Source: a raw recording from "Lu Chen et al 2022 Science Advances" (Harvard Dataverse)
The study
Six head-fixed mice were imaged with a miniscope and a behaviour camera in six sessions each: air, heat or von Frey filament stimuli to the face, with whiskers full or removed. Other mice were recorded by fibre photometry. The authors' code scores stimuli, whisking and wiping.

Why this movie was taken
It is an excerpt of one session in that collection: awake C57 mouse c2h1 on a wheel, whiskers intact, innocuous hand-delivered air puffs (up to 1 s) to the whisker pad every 20-30 s. Puff times were not deposited; a tool or fingertip may enter the camera view. One-photon imaging shows synapsin-GCaMP6f in layer 2/3 of barrel cortex, around the C2 barrel. Large left panel: smoothed local dF/F, broad background subtracted (brighter = more calcium; white = +13.7%); vessel outlines can come from motion or blood volume. Top right: raw fluorescence, half size. Bottom right: the mouse. The 160 frames are 0.2 s each (mean of 4), covering 117.0-149.0 s of 11 min. Brain panels are motion-corrected, contrast fixed. Whisk cycles are not resolved; camera sync is approximate, sub-second lags unreliable. Pixel size unknown.

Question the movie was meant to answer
Does calcium activity in this field change over time during an air-puff session, where, and does any change accompany visible stimuli or movements of the mouse?

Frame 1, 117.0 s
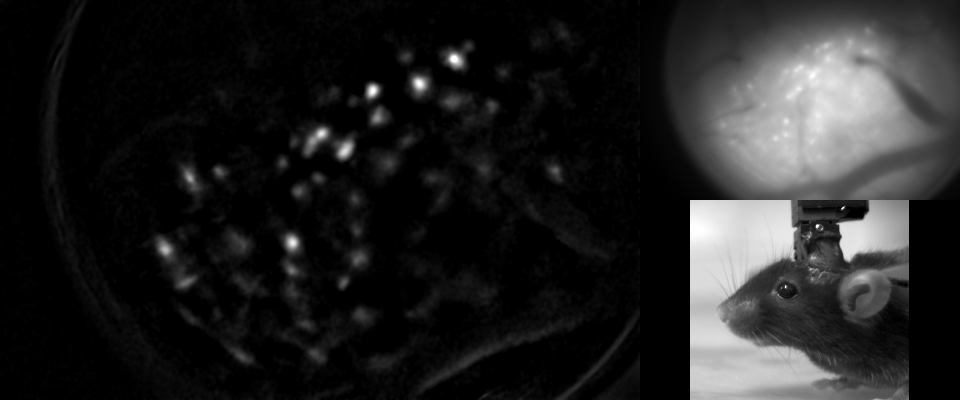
The barrel cortex turns whisker deflection into population activity. Mechanoreceptors around each whisker follicle drive trigeminal neurons, whose signals pass through brainstem and thalamus to a matching cortical barrel, mainly in layer 4, and then up to the layer 2/3 neurons filmed here near C2. When these cells spike, calcium enters and GCaMP6f brightens. The sensor decays over hundreds of milliseconds, so each spot reports recent firing rather than single spikes. From other work, layer 2/3 coding is sparse, and whisking, locomotion and arousal modulate it along with touch. The experiment asks whether gentle air puffs to the whisker pad, or the mouse's own movements, recruit this population, and which cells.

At the start, the cortex is already active without a visible stimulus. A scattered minority of soma-sized spots, probably single neurons or small overlapping groups, carries elevated calcium along an oblique band and in a looser cluster beside it, while much of the field stays dark. The faint lines along the large vessels are more likely blood volume or motion than firing. The mouse is awake, its eye open and whiskers intact, with no tool near its face. This activity could be spontaneous, self-generated by whisking, or left over from an earlier puff; one frame cannot separate these.

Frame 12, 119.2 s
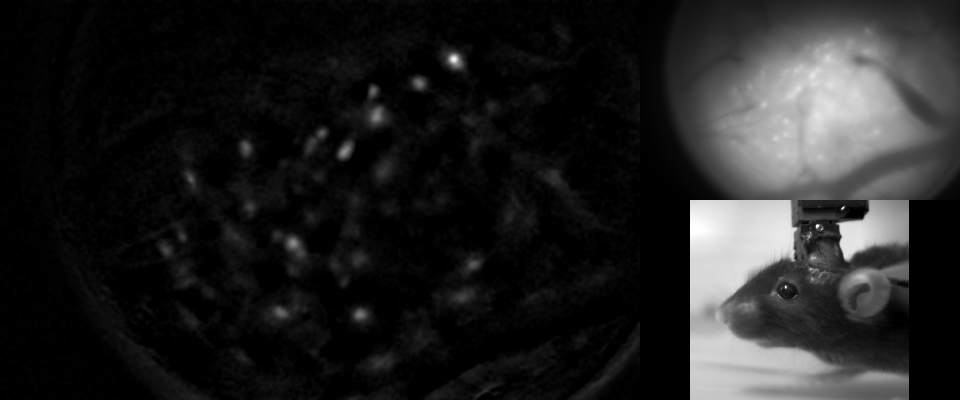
Most of the neurons active at the start are quieting together. Their calcium falls steadily across the oblique band and the looser cluster, already by 117.4 s, which fits the tail of an earlier activity bout. Because the decline lasts about two seconds, longer than a brief GCaMP6f transient usually takes, firing probably tapered off rather than stopping at once. The decline is not uniform: the cell at the far end of the band stays bright, while a few others gain calcium, two by 117.8 s and a few dimmer ones in the lower cluster and beyond it by 119.2 s. Active membership is therefore shifting as overall activity drops.

The mouse starts a movement bout partway through. Its whiskers blur at 117.8 s, the forepaw lifts at 118.0 s and has left view by 118.2 s, and the limbs and snout keep moving through 119.2 s, which fits whisking with running. No tool is visible, though an unseen puff cannot be excluded. The fading began just before this movement, and so far the movement recruits no strong group of cells. A weak field-wide rise remains possible, because broad changes are subtracted from the local signal and raw fluorescence brightens by about 3% as the mouse sets off. The changing vessel outlines probably reflect brain motion or blood volume.

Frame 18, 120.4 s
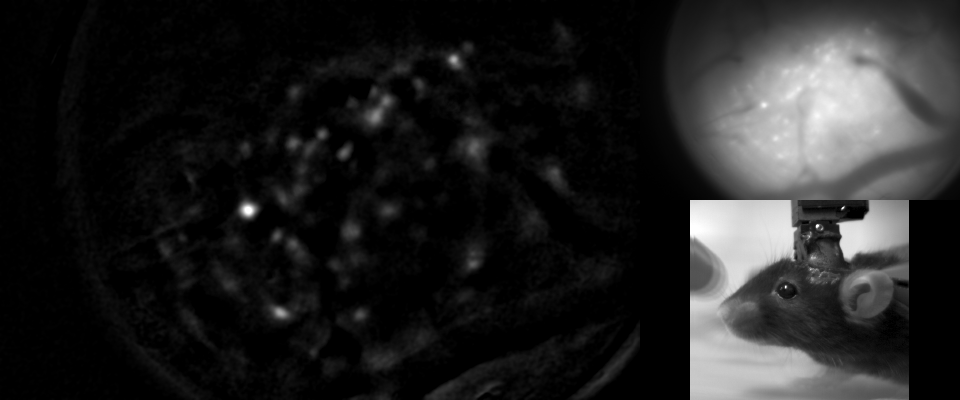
Active membership keeps turning over in layer 2/3, now dominated by one strongly firing cell. This neuron, in the looser cluster beside the oblique band, is still dim at 119.2 s, climbs steeply from 119.4 s and is the brightest spot in the field by 120.0 s, also standing out in raw fluorescence. A climb over several frames suggests repeated spikes, their calcium summing faster than GCaMP6f decays. Meanwhile the cell at the far end of the band and several cluster cells fade, and by 120.4 s weaker signals appear along the band and across the central field, some diffuse enough to be out-of-focus cells or neuropil.

A blunt tool or fingertip enters at 120.2 s and nears the snout by 120.4 s. The strong cell had been rising for almost a second, so this visible approach probably did not start its response, though camera timing is approximate. The whisking and running that began at 117.8 s, or spontaneous firing, could drive it. The movement is now slowing, with a forepaw back in view at 120.2 s. No strong group of cells has followed the tool yet, although raw fluorescence has begun to brighten broadly, and whether air has been delivered is not visible.

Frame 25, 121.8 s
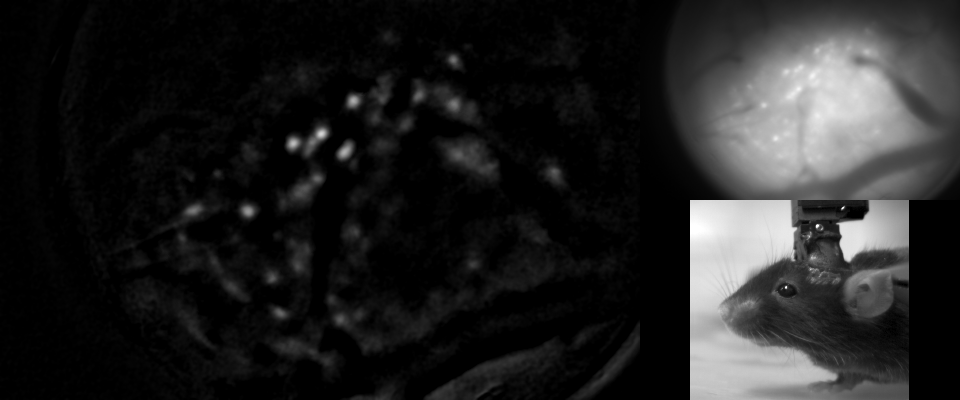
A subset of layer 2/3 neurons is recruited as the tool reaches the snout, but the mouse is stopping at the same moment, so the two causes overlap. Mid-band cells start to gain calcium at 120.4 s and are clearly bright by 120.8 s, along with diffuse patches beside the band that may be neuropil or out-of-focus cells. A neighbouring band cell strengthens later, by 121.6 s. Most of these cells stay bright through 121.8 s, suggesting firing lasted beyond a brief onset burst. Local recruitment is selective: the previously dominant cell dims, and weak central signals fade. Raw fluorescence also brightens broadly, by about 7% between 120.2 and 120.8 s, so a shared neuropil response may lie beneath the selective one.

The mouse plants its forepaw by 120.6 s, ending a bout that began at 117.8 s, just as the tool arrives. Its eyelids narrow at 121.0 s, close at 121.2 s and largely reopen by 121.6 s, while the ear turns; the tool is gone by 121.8 s, leaving the whiskers sharply visible, so nearly still. This blink fits a trigeminal–facial reflex to air or contact, probably marking the stimulus, though the air itself is invisible. The first cells rise about half a second before the blink, so the end of running, the tool's approach and arousal compete with touch as causes. Darkening at the vessel more likely reflects motion or blood volume.

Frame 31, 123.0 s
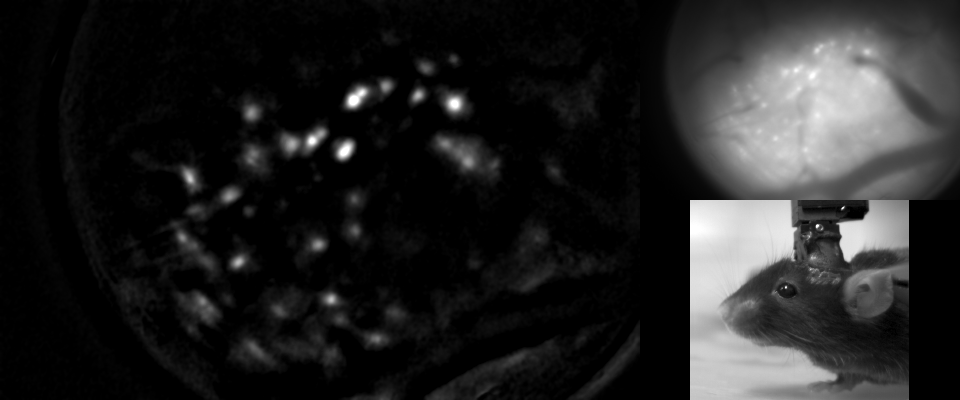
Layer 2/3 activity grows and spreads after the tool has gone, while the mouse sits quietly. Several cells already active in the band climb further from about 122.2 s, and a neighbour at its upper end becomes one of the brightest. Other cells along the band's flank and in the lower cluster strengthen gradually, some only by 122.6-123.0 s. Because GCaMP6f rises faster than this, the slow climb suggests continued or accelerating spiking, not just calcium left from the earlier response. Recruitment remains selective: one lower-band cell fades steadily, and two cells beside the central vessel brighten by about 122.2 s, then weaken.

The eye stays open, posture is stable and the whiskers stay sharp through 122.8 s, so neither a visible stimulus nor overt whisking accompanies most of this second rise; the whiskers blur only at 123.0 s, when the main cells are near their peak. It could be a delayed, recurrent or arousal-related aftereffect of the probable puff. Alternatively, it is spontaneous: in other studies, barrel cortex shows slow, synchronized fluctuations during quiet wakefulness. The fading vessel shadow permits some contribution from brain settling or focus change.

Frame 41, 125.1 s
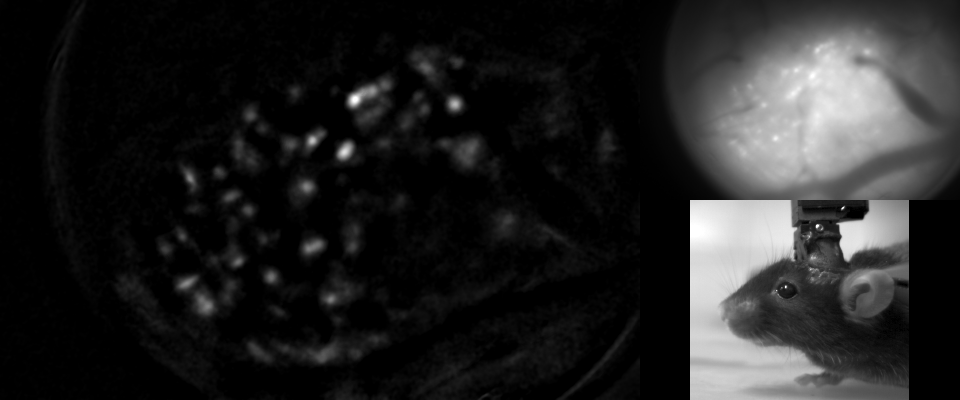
Layer 2/3 activity passes from a few strongly active cells to a larger, dimmer group. The bright band cells fade gradually from about 123.6 s, yet several remain prominent at 125.1 s; a decline this slow suggests firing is tapering rather than stopping abruptly. Meanwhile, other neurons join: the cell that dominated at 120.4 s brightens modestly again from 123.8 s, peaks near 124.5 s and dims, and faint signals below the band and in the lower cluster emerge around 124.0-124.6 s, then become clearly brighter by 125.1 s. One cluster spot broadens into a pair, probably as a neighbour becomes active.

The mouse moves first. Whisking-like blur at 123.0 s is followed by limb movement from 123.2-123.4 s, and the forepaw leaves view by 123.6 s; the ear, turned since the probable stimulus, swings back at the same time. The paw is replanted by 124.4-124.6 s, so most new cells strengthen as the bout ends, as happened near 120.6 s. No tool is visible. Movement, whisking-related input or an arousal change could therefore have recruited them, although spontaneous turnover or an unseen puff remains possible. Changing vessel shadows allow some focus contribution, but the older cells stay in place and fade unevenly, arguing against focus alone.

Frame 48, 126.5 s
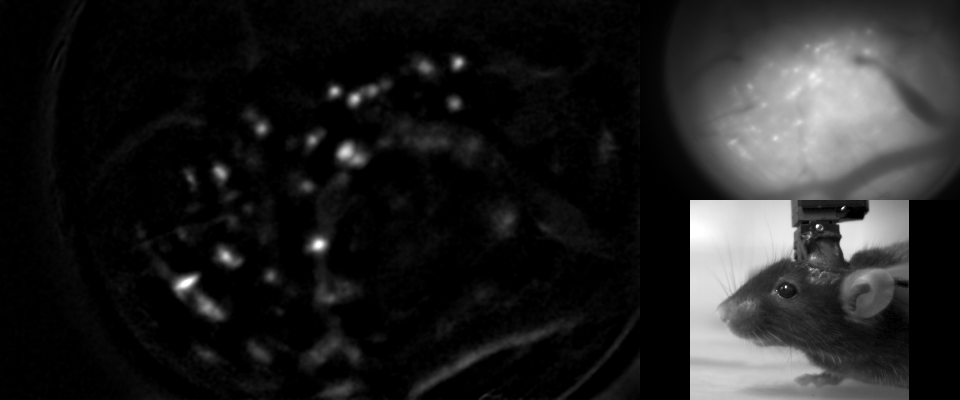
Layer 2/3 recruits a strongly firing set within about a second of the mouse stopping, while many of the dimmer recruits fade. From 125.1 s at least seven cells climb nearly together. Two cells on the outer side of the field peak near 125.7-125.9 s before dimming. One lower-cluster cell and another beside the central vessel climb until about 125.9 s, then stay near their brightest, suggesting repeated firing rather than one brief burst. The latter's elongated spot becomes compact, perhaps as one of two overlapping cells takes over. Neighbours at the upper end of the band and next to a still-bright band cell also strengthen, while an older band cell dims.

The mouse stays still throughout, with sharp whiskers, open eye and no visible tool. The rise therefore needs no movement of its own, but it directly follows the bout that ended near 124.6 s, which favours an aftereffect of movement over unrelated quiet-state activity. Vessel outlines strengthen between 125.5 and 125.9 s, so a focus shift or blood-volume change may exaggerate the contrast, but several cells rose before that.

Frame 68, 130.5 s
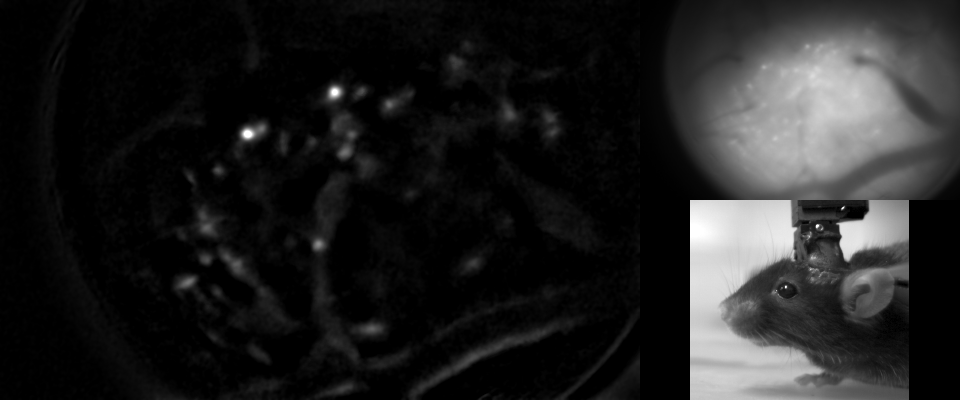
Layer 2/3 activity reorganizes around a few strongly firing cells while much of the previous group quiets. Between 127.1 and 127.9 s, one upper-band cell rises sharply with its immediate neighbour. It stays bright through 130.5 s as the neighbour fades, suggesting prolonged spiking. A cell between the upper band and lower cluster, already active near 125.7 s, fires a second bout that peaks at about 127.6 s, then declines. A nearby one brightens by 128.5 s, dips, and becomes brightest near 129.7-129.9 s, also fitting two separate bouts of firing. Meanwhile, the lower-cluster cell and the one beside the central vessel slowly dim. Fainter spots appear elsewhere by 129.9-130.5 s.

The mouse makes no visible movement: the ear, eye and forepaw hold still and no tool appears, though small whisks or sniffs cannot be excluded. Both the upper-band rise and the later second bouts therefore favour ongoing internal activity, and they involve single cells rather than the broader recruitment that followed the last bout. Vessel outlines grow more continuous, so blood volume or focus may contribute to the gradual dimming, but not readily to these isolated rises.

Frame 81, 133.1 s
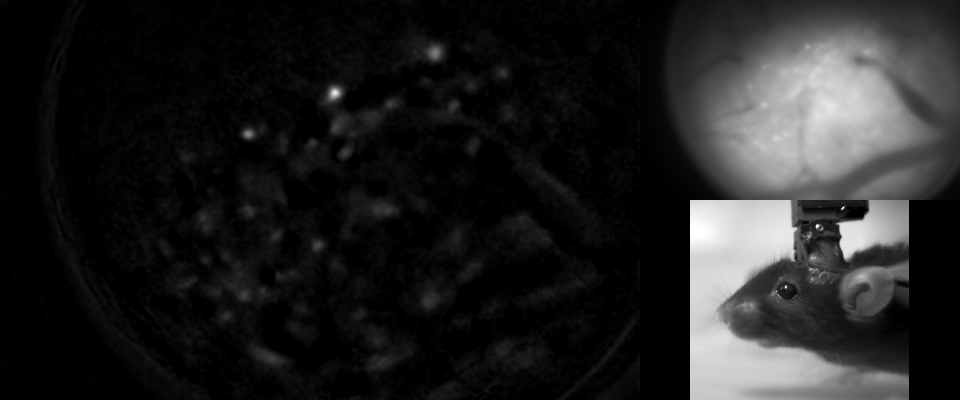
Layer 2/3 shifts from a few strongly firing cells to a broader, dimmer pattern as the mouse starts a movement bout. One of the two brightest band cells is already losing calcium by 130.9-131.3 s, and the outer-side cells weaken too, so quieting starts before the visible movement. The other bright band cell stays strong through 132.7 s, then dims only partly, suggesting continued firing. The snout blurs from about 131.5 s, and by 131.9 s the forepaw leaves view; the back then arches and a paw reappears at 132.7 s, consistent with whisking and stepping.

Strong single-cell signals fall to the lowest level so far, then many faint spots appear in the lower cluster and centrally by 133.1 s, while one cell beyond the upper band brightens sharply. Movement-related input or arousal may drive this, about a second after onset; no tool is visible. Raw fluorescence, in contrast, brightens across the field by about 6% within half a second of the bout's start. That could be shared neuropil calcium, which the local signal subtracts, or a focus or blood-volume change. The central vessel's positive signal disappears by 132.7 s and the vessel is darker relative to the brighter tissue, so blood absorption or a focus shift could alter the diffuse pattern, but less readily that isolated new cell.

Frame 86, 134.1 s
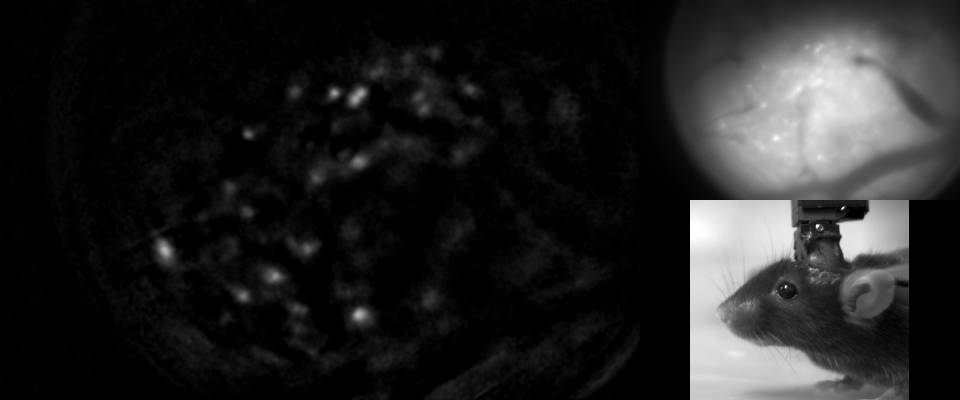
Layer 2/3 recruits a second, more distinct set of neurons as the mouse's movement bout winds down. The first additions appear at about 133.5 s, with one cell at the outer edge of the lower cluster and another below the cluster, and both keep climbing through 134.1 s, suggesting continued spiking. A closely spaced pair beside the bright upper-band cell then switches on between 133.7 and 133.9 s, together with cells lower in the band and in the cluster. Meanwhile, that bright cell loses calcium and the one beyond the upper band fades within about a second, so its activation was brief.

The mouse plants a forepaw by 133.5 s, and its whiskers are sharp by 133.9-134.1 s, with the eye open and no tool visible. The new activity therefore follows stepping and probable whisking, perhaps through reafferent touch, arousal or movement-end signals, although spontaneous turnover remains possible. Vessel outlines shift at 133.5 s, so refocusing may help the first cells appear, but not readily the later, separate pair.

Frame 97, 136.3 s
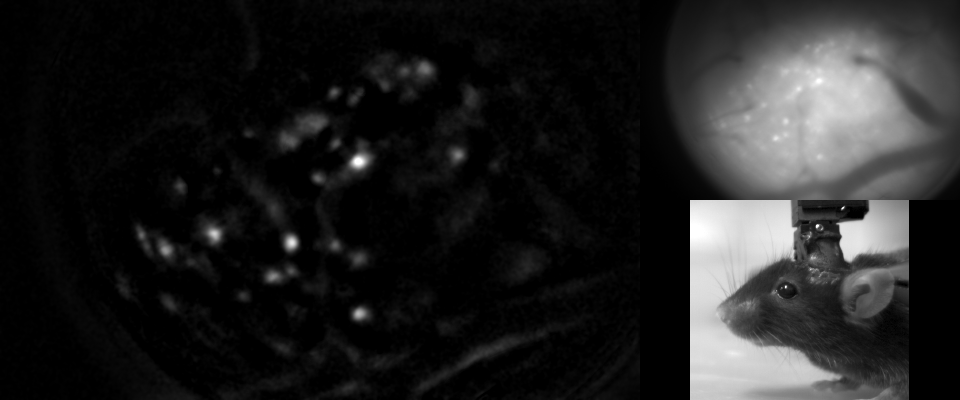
Layer 2/3 activity builds after the mouse has stopped moving, passing from the cells recruited at the end of the bout to a new group. A mid-band cell and its neighbour, both already rising at 134.1 s, gain calcium together until about 135 s, but by 136.3 s the neighbour has faded while the first stays among the brightest in the field, which suggests a longer spike train. A lower-cluster cell, barely visible at 134.1 s, climbs until about 135.5 s and dims only slightly afterwards, and another nearer the field's edge is still rising at 136.3 s. Meanwhile, the upper-band pair and the outer-edge cell decline. The cell below the cluster peaks near 134.9 s and stays fairly bright, so turnover is partial.

The forepaw stays planted, the eye open, and no tool appears. The whiskers blur and the snout swells briefly near 135.1 s, which fits a short whisk or sniff, but most of the new cells were rising before it. Lingering arousal or recurrent activity after movement could sustain this firing, as could spontaneous quiet-state activity. Vessel outlines strengthen at 134.9 s and shift later, so focus or blood volume may shape the diffuse band signals, but not readily these opposite, cell-specific changes.

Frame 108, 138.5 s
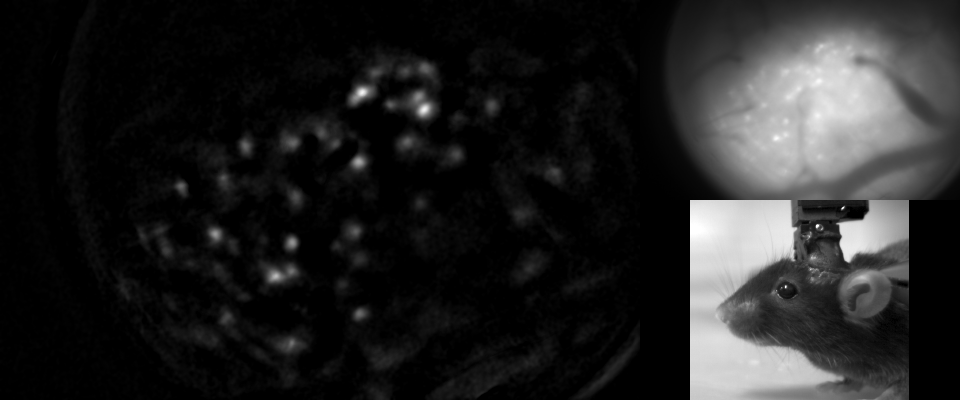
Layer 2/3 switches from a few fading, strongly active cells to a widespread new group as another movement bout winds down. The mid-band cell and the lower-cluster cells lose calcium gradually, and the cell nearer the field's edge peaks around 137.1 s, then declines. The whiskers blur by 136.7 s, a forepaw lifts by 137.1 s and leaves view by 137.5 s, consistent with whisking and stepping, yet few cells join at first. By 138.1 s, with the paw back in view, upper-band cells switch on; by 138.5 s two spots there dominate, and dimmer cells appear along the band, centrally and in the lower cluster.

This repeats the sequence of the bouts that ended near 120.5, 124.6 and 133.7 s: recruitment more than a second after onset, here again with no tool visible. Four bouts in a row strengthen a link to movement, probably through delayed arousal, reafferent touch or movement-end signals. The delay is notable, because in other work about a third of layer 2/3 barrel neurons increase activity at running onset [PMC6565743]; a broad early rise could be lost here with the subtracted background, and raw fluorescence does brighten by about 3% as the bout starts. The central vessel's signal again disappears, so blood volume or focus may shape the faint spots, but less readily the strong upper-band rise.

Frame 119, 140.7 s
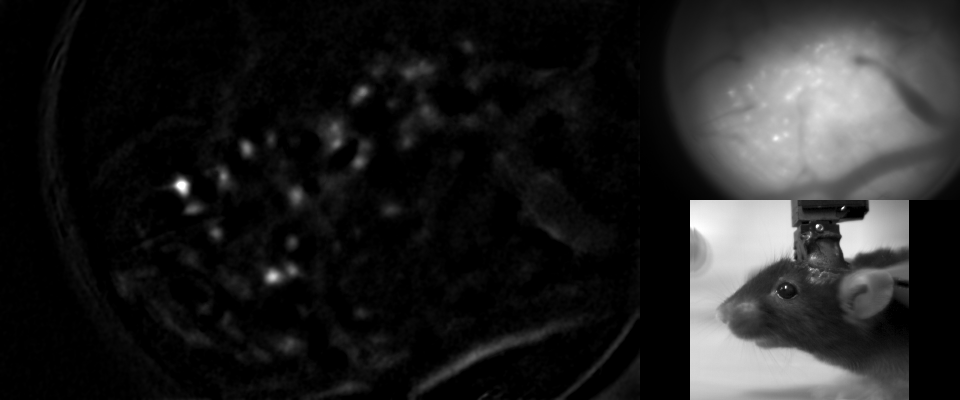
Layer 2/3 activity shifts from the upper band toward the opposite side of the field, all before a new stimulus could arrive. The upper-band cells recruited at the end of the last bout lose calcium from about 138.9 s. Meanwhile, two cells across the field, already rising at 138.5 s, climb further: one peaks near 139.3 s and fades, while the other, at the field's outer side, keeps rising and dominates by 140.3-140.7 s, suggesting sustained firing. A weaker central cell comes and goes around 139.5-139.9 s.

Both rises start within half a second of the mouse stopping and continue while it holds still with sharp whiskers until 139.5 s, so they belong with the post-movement recruitment, though spontaneous turnover is possible. Its whiskers then blur from 139.7 s, probably whisking, and the forepaw lifts by 140.5 s as a new running bout begins, which could help sustain the outer cell. A blurred tool or fingertip appears ahead of the snout only at 140.7 s, about 20 s after the previous one, and contact is not visible. Running therefore begins just before the tool is seen, as it did before the first approach. The transient glow along the central vessel is more likely blood volume or focus than firing.

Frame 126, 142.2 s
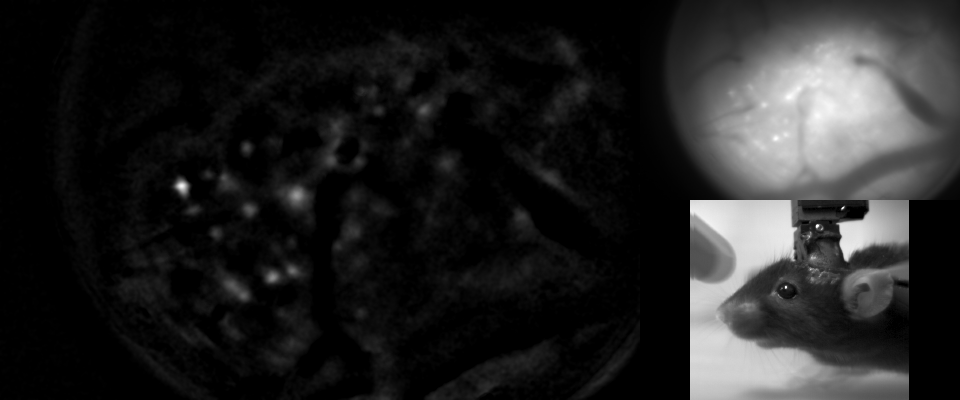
Layer 2/3 shows no strong cell-by-cell recruitment as the tool reaches the face; most active cells quiet instead. The dominant outer cell stays bright but loses about a quarter of its signal by 142.2 s, while upper-band cells and the lower-cluster pair lose calcium. The exceptions are modest: a mid-band cell holds its signal, a lower-cluster neighbour strengthens from about 141.8 s, and faint central signals appear. Raw fluorescence brightens across the field, by roughly 10% from 140.5 to 142.2 s, so a broad response shared by neuropil may be hidden from the local signal, although movement and focus could also contribute.

The tool nears the snout by about 141.1 s, the eyelids half-close at 141.1-141.3 s and the ear turns at 141.3 s, the same reaction as at 121.0-121.2 s but with an incomplete blink. A puff or contact is therefore probable, though the air is unseen and the stimulus may have been weaker. The tool shifts at 141.4-141.6 s and stays in view, while the forelimbs keep stepping. In other studies, active whisking can reduce cortical responses to passive deflection, which may explain the weaker recruitment: the mouse was already running here, whereas it was stopping at the first approach.

The central vessel darkens from about 141.8 s relative to the tissue, as in earlier movement bouts. Its own raw brightness does not fall, so brighter tissue beside an absorbing vessel can explain the contrast; dilation or a focus shift could add to it.

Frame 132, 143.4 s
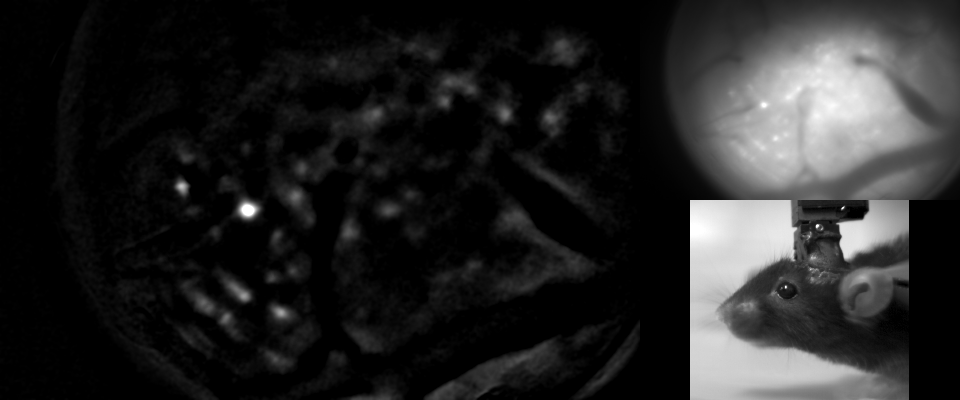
Layer 2/3 concentrates firing in one neuron it has used before, then recruits a dimmer, spread-out group as the mouse keeps moving after the tool withdraws. The neuron lies between the outer-side cell and the mid-band cell, at the same site as the cell that dominated at 120.0-120.8 s, so it is most likely the same cell. It is modest at 142.2 s, climbs from 142.4 s and dominates by 143.0-143.4 s, also standing out in raw fluorescence. A rise lasting about a second suggests a sustained spike train. The outer cell and mid-band cell dim meanwhile, so the gain is selective.

The tool is gone by 142.4 s, yet the snout and whiskers stay smeared, the ear shifts and a forepaw appears around 142.6-142.8 s, then leaves view, consistent with whisking and stepping. Both strong episodes of this neuron begin during running near a tool approach. The first rose before the tool was visible, and the same site brightened weakly during the three bouts between them, without a tool, which favours self-generated input or arousal over the puff; a delayed puff response could still have enlarged this one. By 143.0-143.4 s, weaker spots strengthen in the lower cluster and across the field near the large vessel. Many are diffuse or streaked and the central vessel stays dark against the tissue, so motion, focus or blood volume may shape this broader pattern more than the compact neuron.

